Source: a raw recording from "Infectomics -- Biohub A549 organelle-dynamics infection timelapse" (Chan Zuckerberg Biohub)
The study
Live A549 human lung adenocarcinoma cells carrying a fluorescent organelle reporter are filmed over time on Mantis, a combined label-free and light-sheet fluorescence microscope, as uninfected controls or after infection with Zika or dengue virus. With this marker there are 12 control, 12 dengue and 6 Zika fields.

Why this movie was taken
It is one dengue field (MOI 5, well B2) of this systematic collection, not chosen for what it shows. Top panel: fluorescence, green = SEC61B (endoplasmic reticulum). A viral sensor (magenta) is listed, but this well shows only background there, so its cells appear to lack it; no channel reports which cells are infected. Bottom panel: label-free phase of the same field, one plane. 50 frames, 30 min apart, from 4 h to 28.5 h after infection (assuming the archive's stated time is that of the first frame); 0.170 µm per pixel. Fluorescence is a projection that may not span the whole cell depth, shown with gamma 0.7 and fixed contrast; the brightest parts can saturate. Bleaching, drift and focus are not corrected. Other fields of this well may overlap it, so they are not independent replicates.

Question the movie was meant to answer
Do the endoplasmic reticulum signal and the cells' appearance in phase change over this period after dengue virus is added, and if so how and when, compared with uninfected cells?

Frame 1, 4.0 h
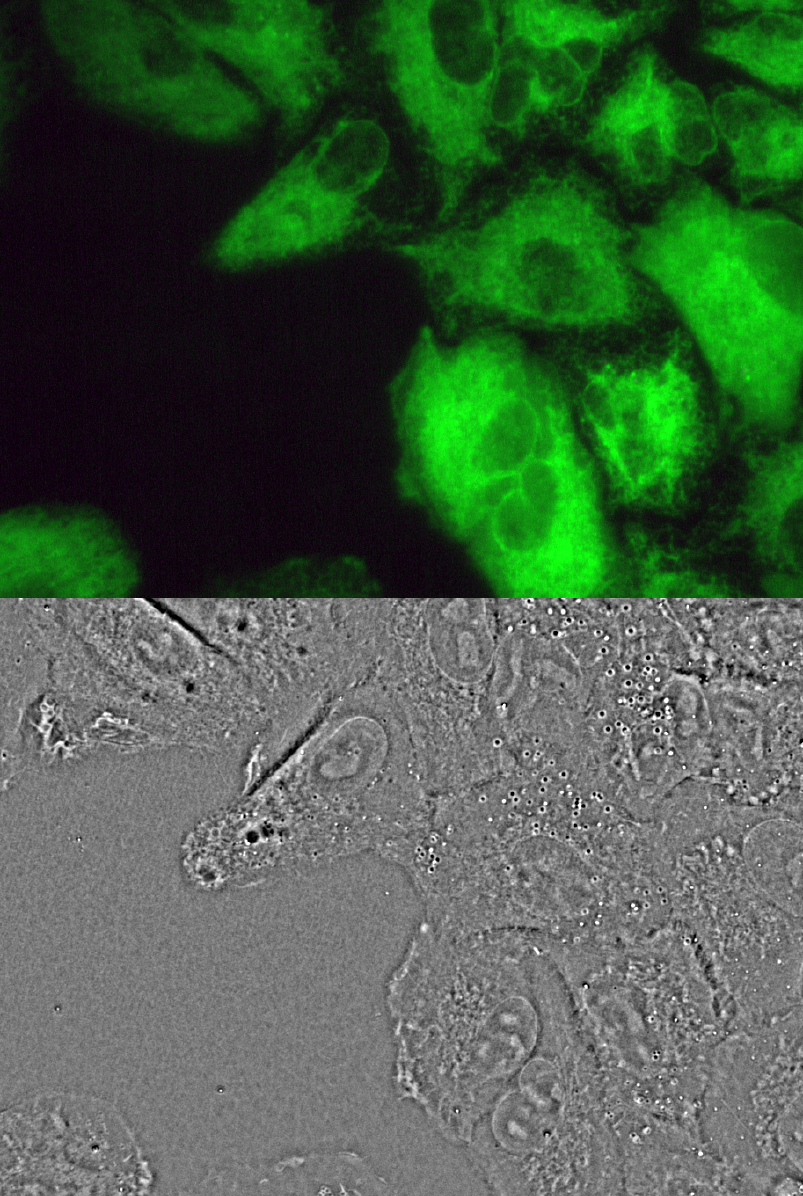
These A549 lung epithelial cells carry labelled SEC61B, a subunit of the translocon through which new secretory and membrane proteins enter the endoplasmic reticulum (ER). The marker follows one continuous membrane system: the nuclear envelope, dense sheets around the nucleus and fine tubules toward the periphery. Dengue, a positive-strand RNA virus, depends on this organelle. In other work its polyprotein is made at ER-bound ribosomes and its genome is copied in pockets pushed into the ER membrane, so infection may remodel the network and eventually stress or kill the cell.

At 4 h, when infection would probably still be at entry and early translation, the cells look intact. They spread as a sheet beside an open gap, with smooth nuclear envelopes, distinct nucleoli in phase and a lacy peripheral ER. One bright cell at the gap holds several nuclei or nuclear lobes, and its right-hand neighbour has unusually coarse, dense ER around the nucleus. Small round refractile bodies, probably lipid droplets or vesicles, crowd some cells.

SEC61B brightness already differs widely between cells, most simply through uneven reporter expression and cell thickness. Neither brightness nor the coarse ER identifies an infected cell, so the informative evidence will be change within individual cells, compared with uninfected controls.

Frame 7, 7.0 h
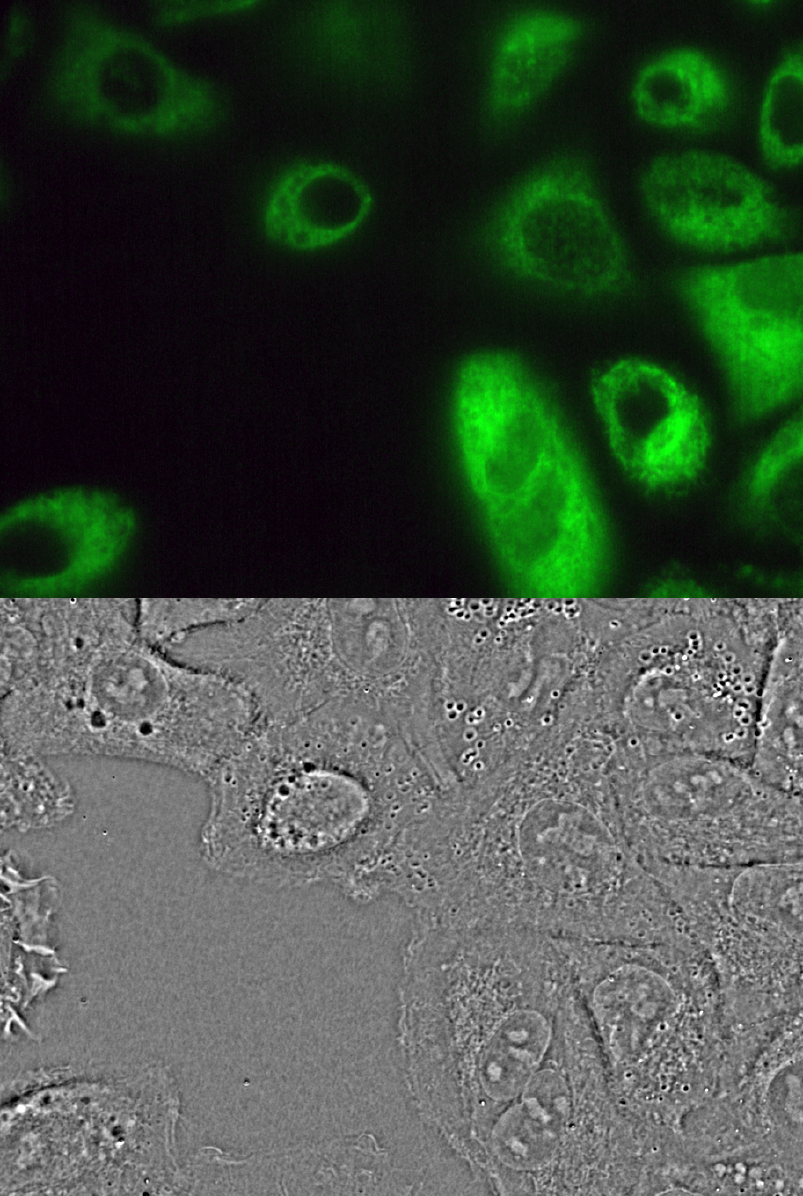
The sheet is still migrating and reshaping, with no clear sign of virus-driven ER change. The cell at the gap gave up its tapered, ruffling front between about 5 and 6 h. Its thick body gathered around the nucleus, dark vacuoles or droplets clustered beside it, and a broad thin lamella stayed spread in phase. This is probably a change of migration direction; early rounding before division or stress is possible, but its nuclear envelope is still a closed ring at 7 h. Ruffling cells also enter from the far side of the gap.

The loss of peripheral ER at 7 h is probably a shift of the imaged depth rather than ER collapse: it hits nearly all cells within one 30-min step, while phase shows their margins still spread. Until then, the coarse-ER neighbour kept its dense ER beside the nucleus. The multilobed cell now looks mainly binucleate, with two large nuclei pressed together.

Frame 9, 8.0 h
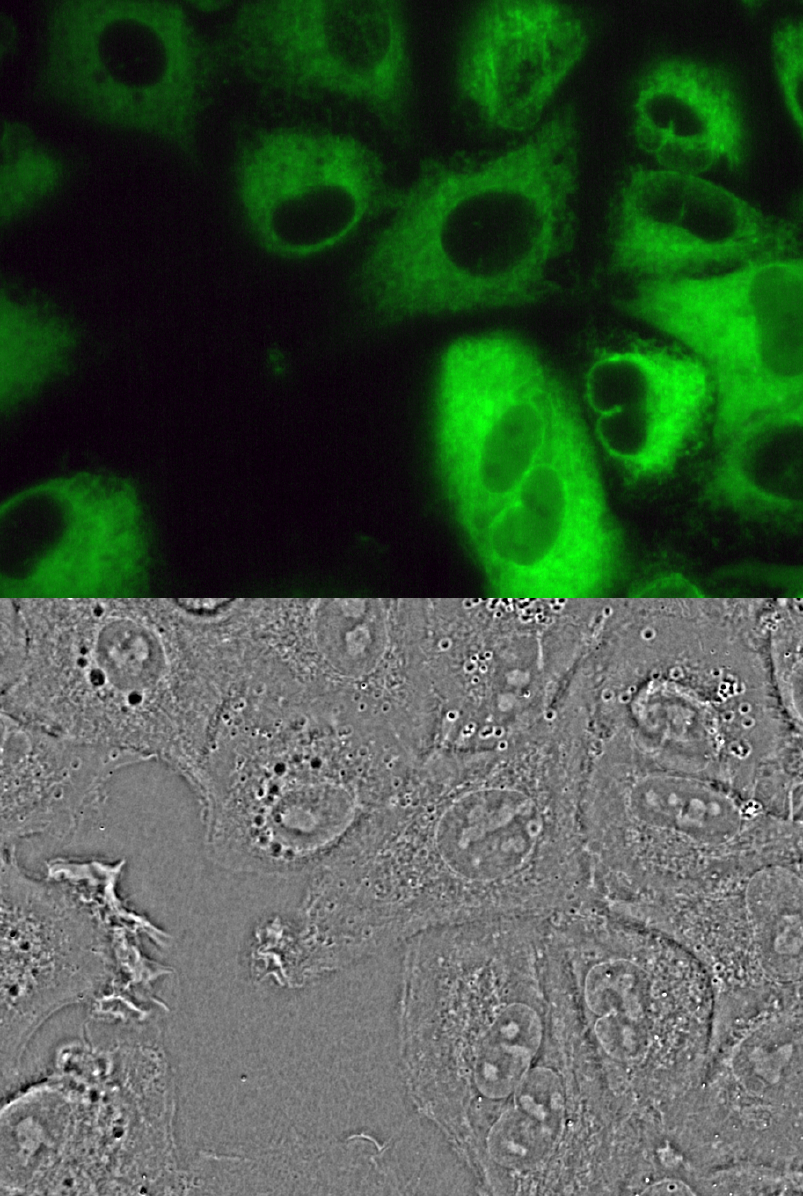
The cells are closing the gap from both sides, and the ER gives no clear sign of viral remodelling. The middle cell drives a ruffled protrusion into the open space by 7.5 h, and its nucleus follows by roughly 10 µm over the hour. Ruffling cells on the far side also advance, as expected of actin-driven migration.

Peripheral ER reappears in nearly all cells by 7.5 to 8 h, supporting the earlier reading that its loss was a change in imaged depth. The vacuole-rich cell at the gap again shows broad ER and a flatter body around an intact nuclear envelope, which weakens the case for mitotic rounding.

SEC61B now outlines two closed nuclei in the binucleate cell and a deep envelope cleft in its coarse-ER neighbour. Phase also shows that nucleus indented, where it looked oval at 7 h, so the fold may be new, although focus could have hidden it. Dense ER beside it or crowding may bend the envelope; folds in two other cells do not identify infection.

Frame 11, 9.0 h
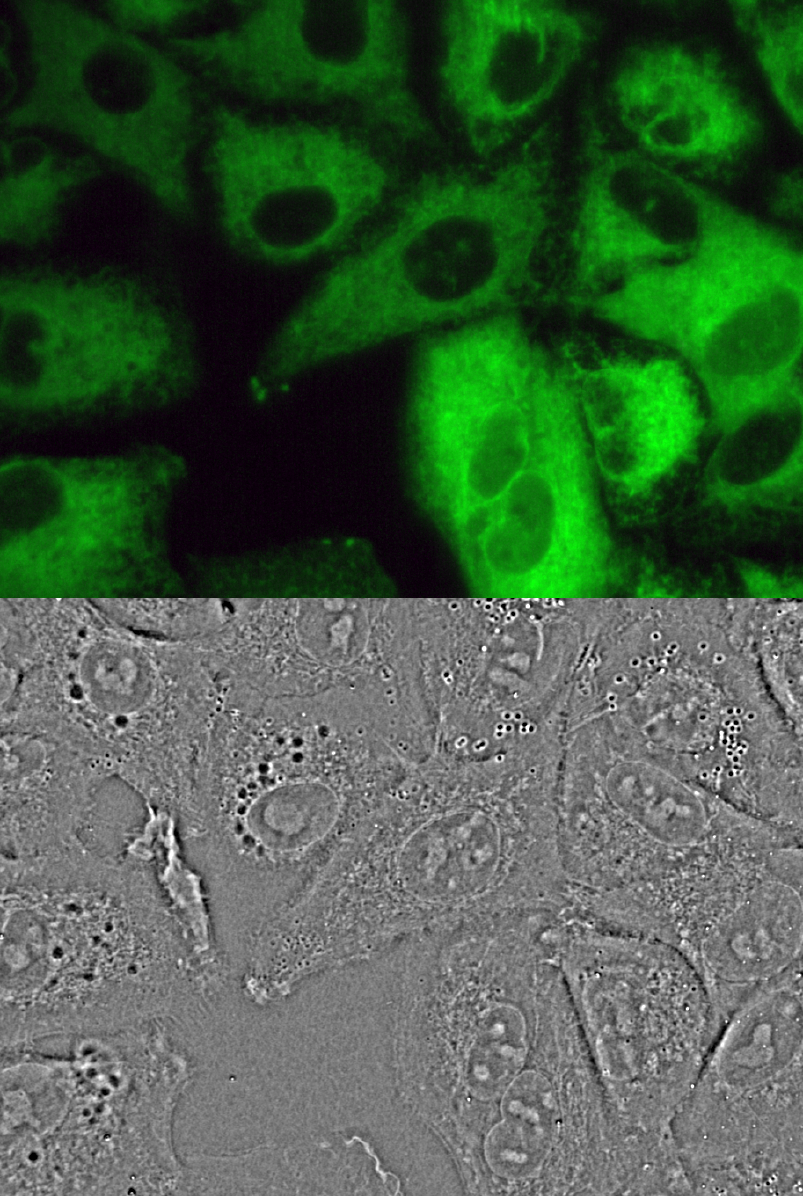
The cells keep closing the gap, and their ER moves forward behind the advancing edges. On the far side, the upper cell's SEC61B front advances by roughly 15 µm, more than the ruffling margin ahead of it in phase, so the ER and cell body are catching up with the lamella. The middle cell narrows its protrusion to a point, and ER now fills it almost to the ruffled tip. ER tubules probably follow microtubules into protrusions built by actin. Another cell spreads in from the lower side with thin, faint ER.

The coarse-ER neighbour shows the clearest local change: by 8.5 h ER veils its cleft nucleus, and at 9 h the nucleus is also harder to trace in phase. Its body may have thickened between neighbours, or the nucleus may have shifted in depth. Envelope breakdown is possible but unsupported, since envelope segments remain. The vacuole-rich cell at the gap keeps a closed envelope. None of this identifies a dengue effect.

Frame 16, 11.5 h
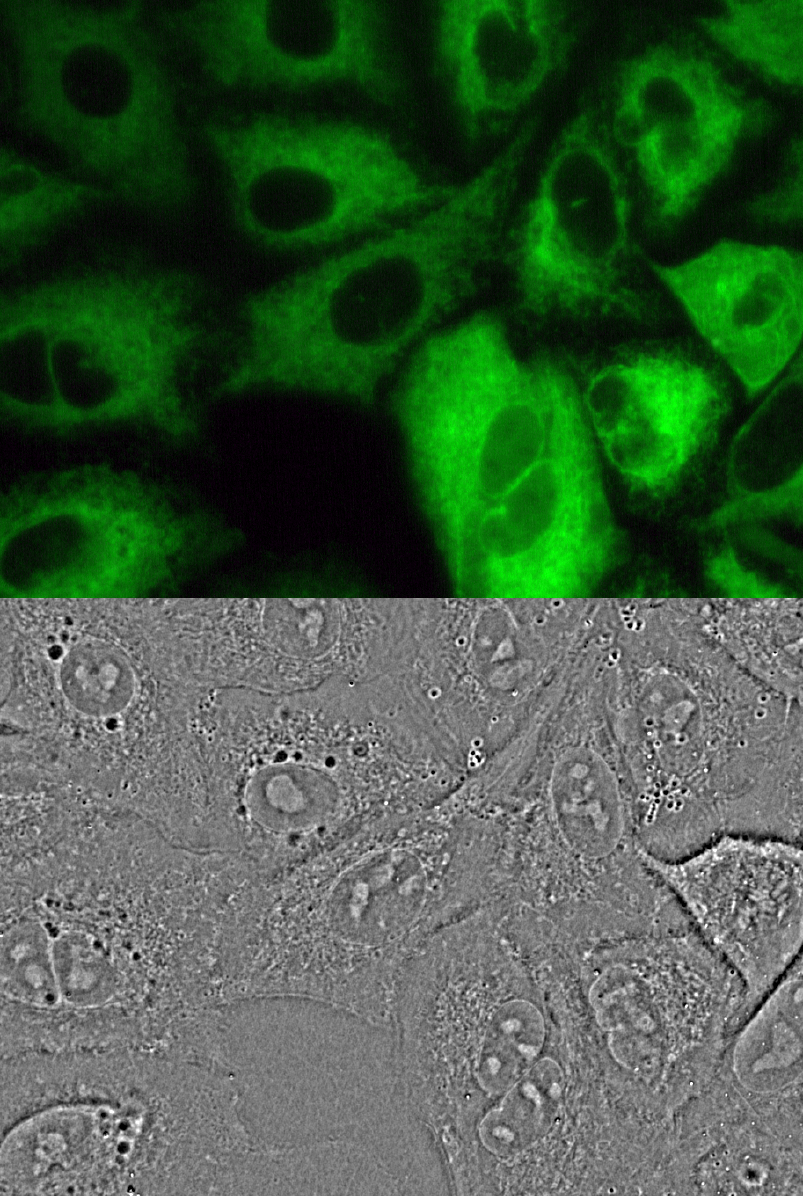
One cell at the sheet's far right abruptly retracts between 11 and 11.5 h. Its spread body draws into a thick, angular shape with sharp phase edges, and SEC61B membranes now crowd a smaller, irregular nuclear outline. This could be early mitotic rounding or a contractile or stress response. No condensed chromosomes or blebs are clear, so neither division nor dengue-induced death is established.

The other cells mostly finish closing the upper gap. The far-side cell's ruffle disappears as its lamella reaches the middle cell, which exchanges its pointed tip for a broader front as its nucleus moves forward. Loss of ruffling on contact fits contact inhibition of locomotion, known from other cell types. The far-side cell now shows two nuclei or deep lobes divided by SEC61B membrane.

The coarse-ER cell shows its lobed envelope again by 11 h, so its earlier veiling was not envelope breakdown. Its dense ER predates this interval and remains non-diagnostic of infection.

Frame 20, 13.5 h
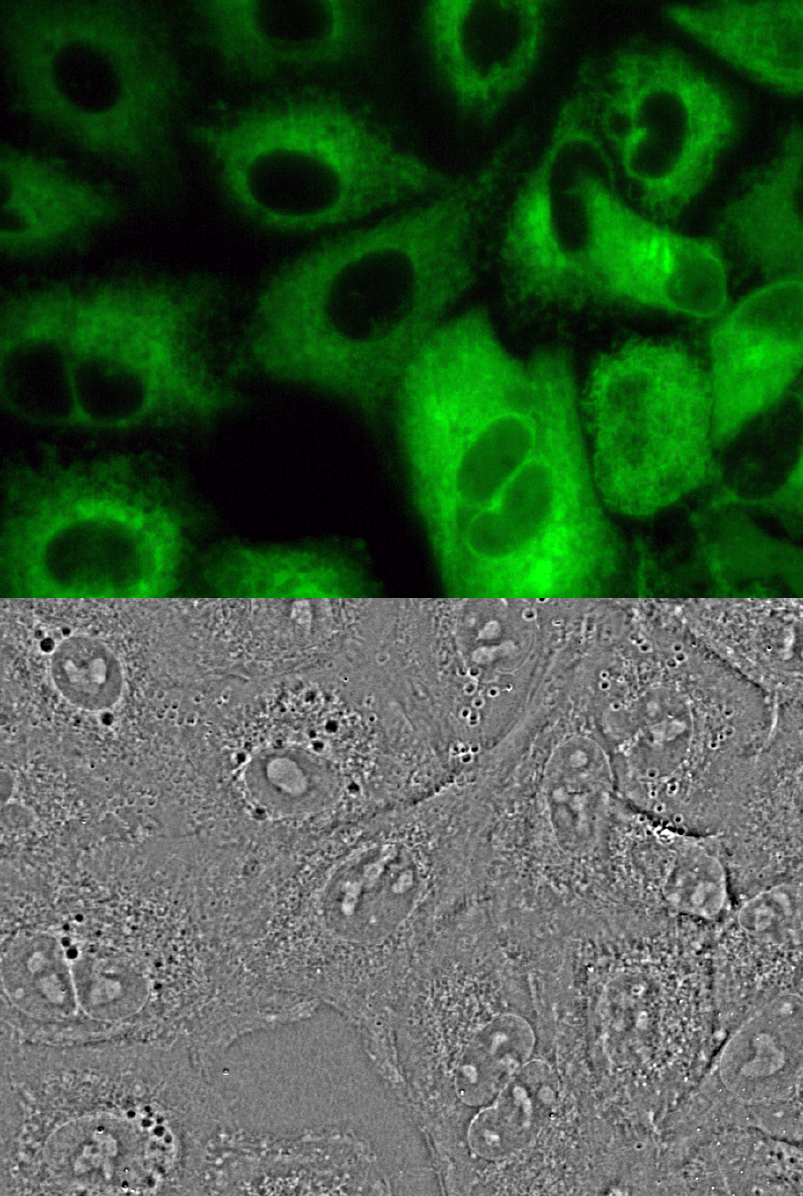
The retracting cell at the far right has divided, so its contraction was mitotic rounding rather than the stress response also considered earlier. By 12 h two compact, refractile daughters occupy its place. Chromosome separation was not resolved, but the daughters spread again, and by 13 h SEC61B outlines a closed nuclear envelope in each, as expected when ER membranes re-envelop the chromosomes. The left daughter sends an ER-filled process over or under its neighbour's nucleus while its own nucleus stays at the opposite end. At least this cell could complete division here, although its infection status is unknown.

The coarse-ER cell changes next. Its one-sided dense ER evens out after 12.5 h, and by 13.5 h a fine mesh covers the body and hides the nuclear outline, while granules surround the nucleus in phase. It may be thickening before mitosis, but redistribution, a depth change or viral remodelling remain possible.

Another ruffling cell enters the remaining gap from below, narrowing it further.

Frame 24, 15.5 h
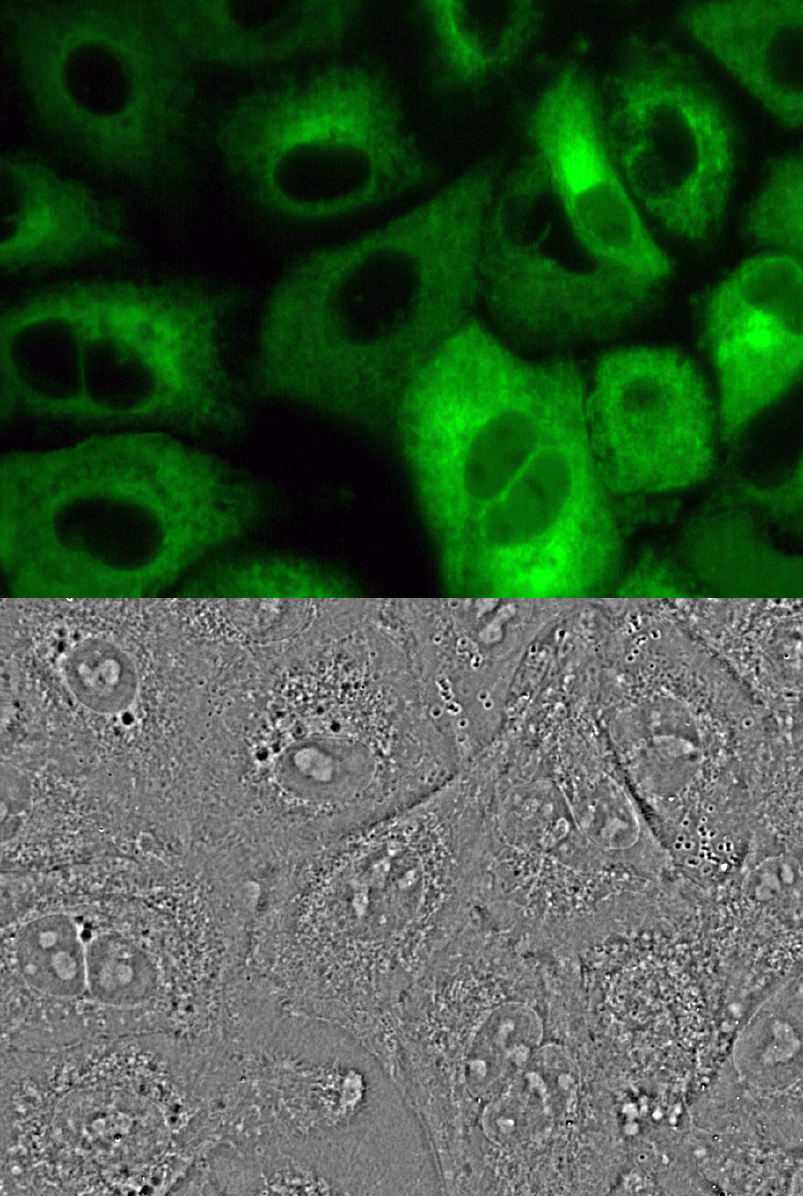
The left daughter of the earlier division is migrating as a polarized cell. It swings into a slender body beside the cell with the cleft nucleus, its ER-filled process leads away from its sister, and its nucleus follows, with a tapered tail behind. Dense SEC61B membrane sits just ahead of the nucleus. It crosses a dimmer neighbour, whose nucleus looks crescent-shaped at 14 h, probably through overlap or compression.

The coarse-ER cell slowly contracts, mainly lengthwise. Its fine mesh persists around one small dark hollow, either an exposed part of the nucleus or a vacuole. By 15.5 h granules hide the nucleus in phase, and refractile bodies lie at its lower margin, possibly blebs or debris. With no division after two hours, pre-mitotic thickening is less likely; stress or viral remodelling remains possible but unproven.

Beside the gap, the lower-left cell spreads its ER from 14 h, and a ruffling margin ahead of it advances roughly 15 µm between 15 and 15.5 h, narrowing the opening.

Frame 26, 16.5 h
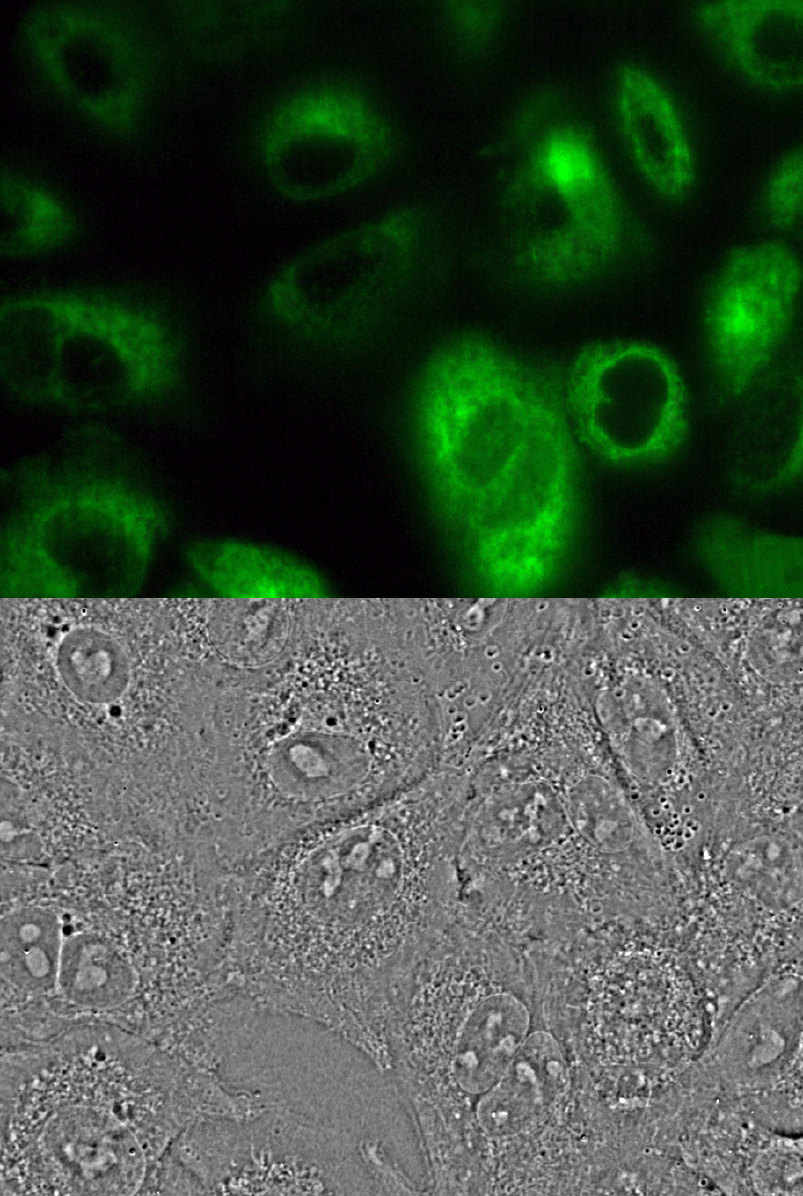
The coarse-ER cell now shows that it kept a closed nuclear envelope while thickening. Two hollows appear in its ER mesh at 16 h; by 16.5 h SEC61B encircles one large, indented nucleus with a thick collar of ER, so the single hollow at 15.5 h was probably a nuclear lobe, not a vacuole. Neighbours lose peripheral ER in the same step, although phase still shows them spread, and ER veils the binucleate cell's nuclei. The imaged depth has therefore probably moved upward, revealing a nucleus that sits above the mesh seen before. That supports rounding up more than envelope loss. Granules still crowd this cell in phase; delayed mitosis, stress or infection remain possible.

The lower-left cell reverses its advance into the gap. By 16 h its ruffling tip is gone, leaving streaks like retraction fibres, its ER edge has drawn back by roughly 10 µm, and the opening widens. This probably reflects failed adhesion of an exploratory protrusion, with no evident link to dengue.

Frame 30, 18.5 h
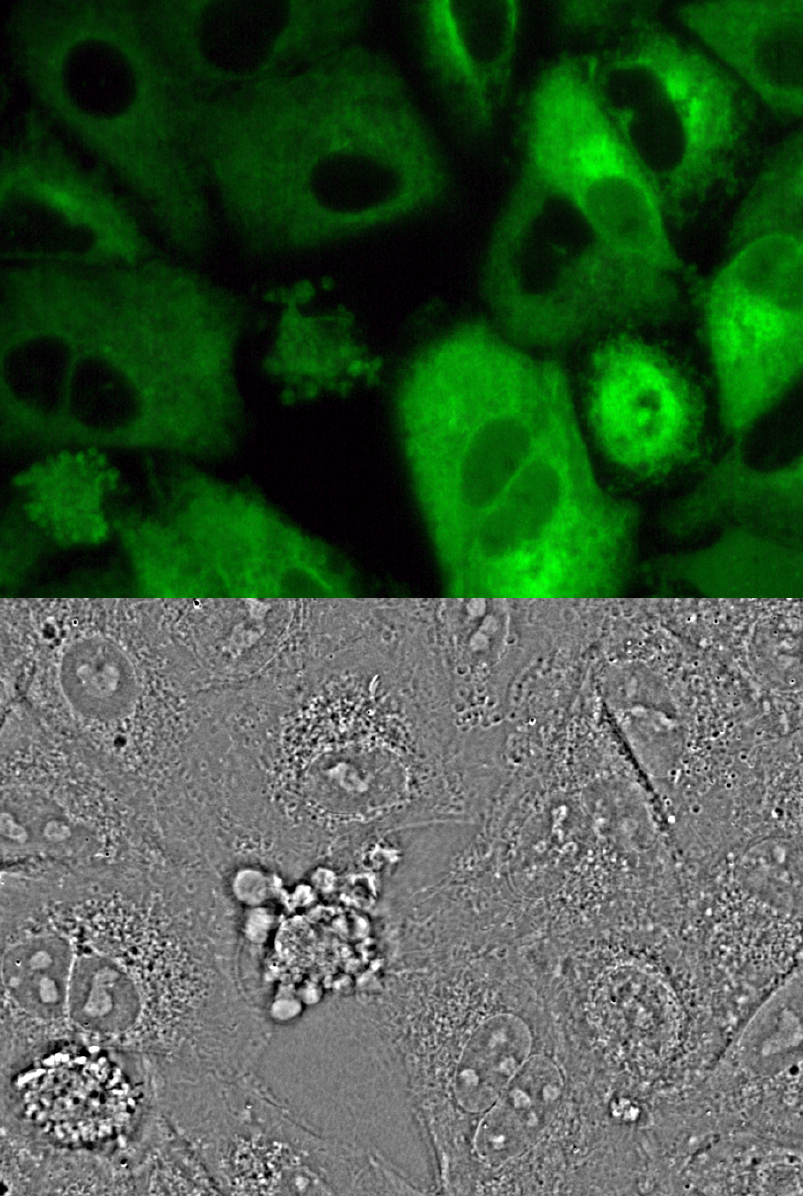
Two cells now appear to be dying, the first clear cell loss in this field. The lower-left cell, probably the one that had withdrawn from the gap, is still spread with a closed nuclear envelope at 17 h, but by 17.5 h it has contracted and is blebbing, and by 18.5 h it is a compact, granular mass. The middle cell follows abruptly: it is spread with nucleoli visible at 18 h, then shrunken and covered in blebs at 18.5 h. SEC61B fills its core and many small blebs but not the largest, smooth ones, which are probably mostly ER-poor fluid. By then neither cell shows a nuclear outline. Cortical contraction with blebbing fits apoptosis better than mitotic rounding. Three uninfected fields show no such blebbing corpses by this time, so dengue is a reasonable suspect, although these cells' infection status is unknown.

The coarse-ER cell survives. ER covers its nucleus again, while phase still shows the nuclear margin; peripheral ER returns in neighbours too, so a depth change is likely. The binucleate cells show no clear ER remodelling, but the cleft-nucleus cell begins to gather brighter ER on one side of its nucleus.

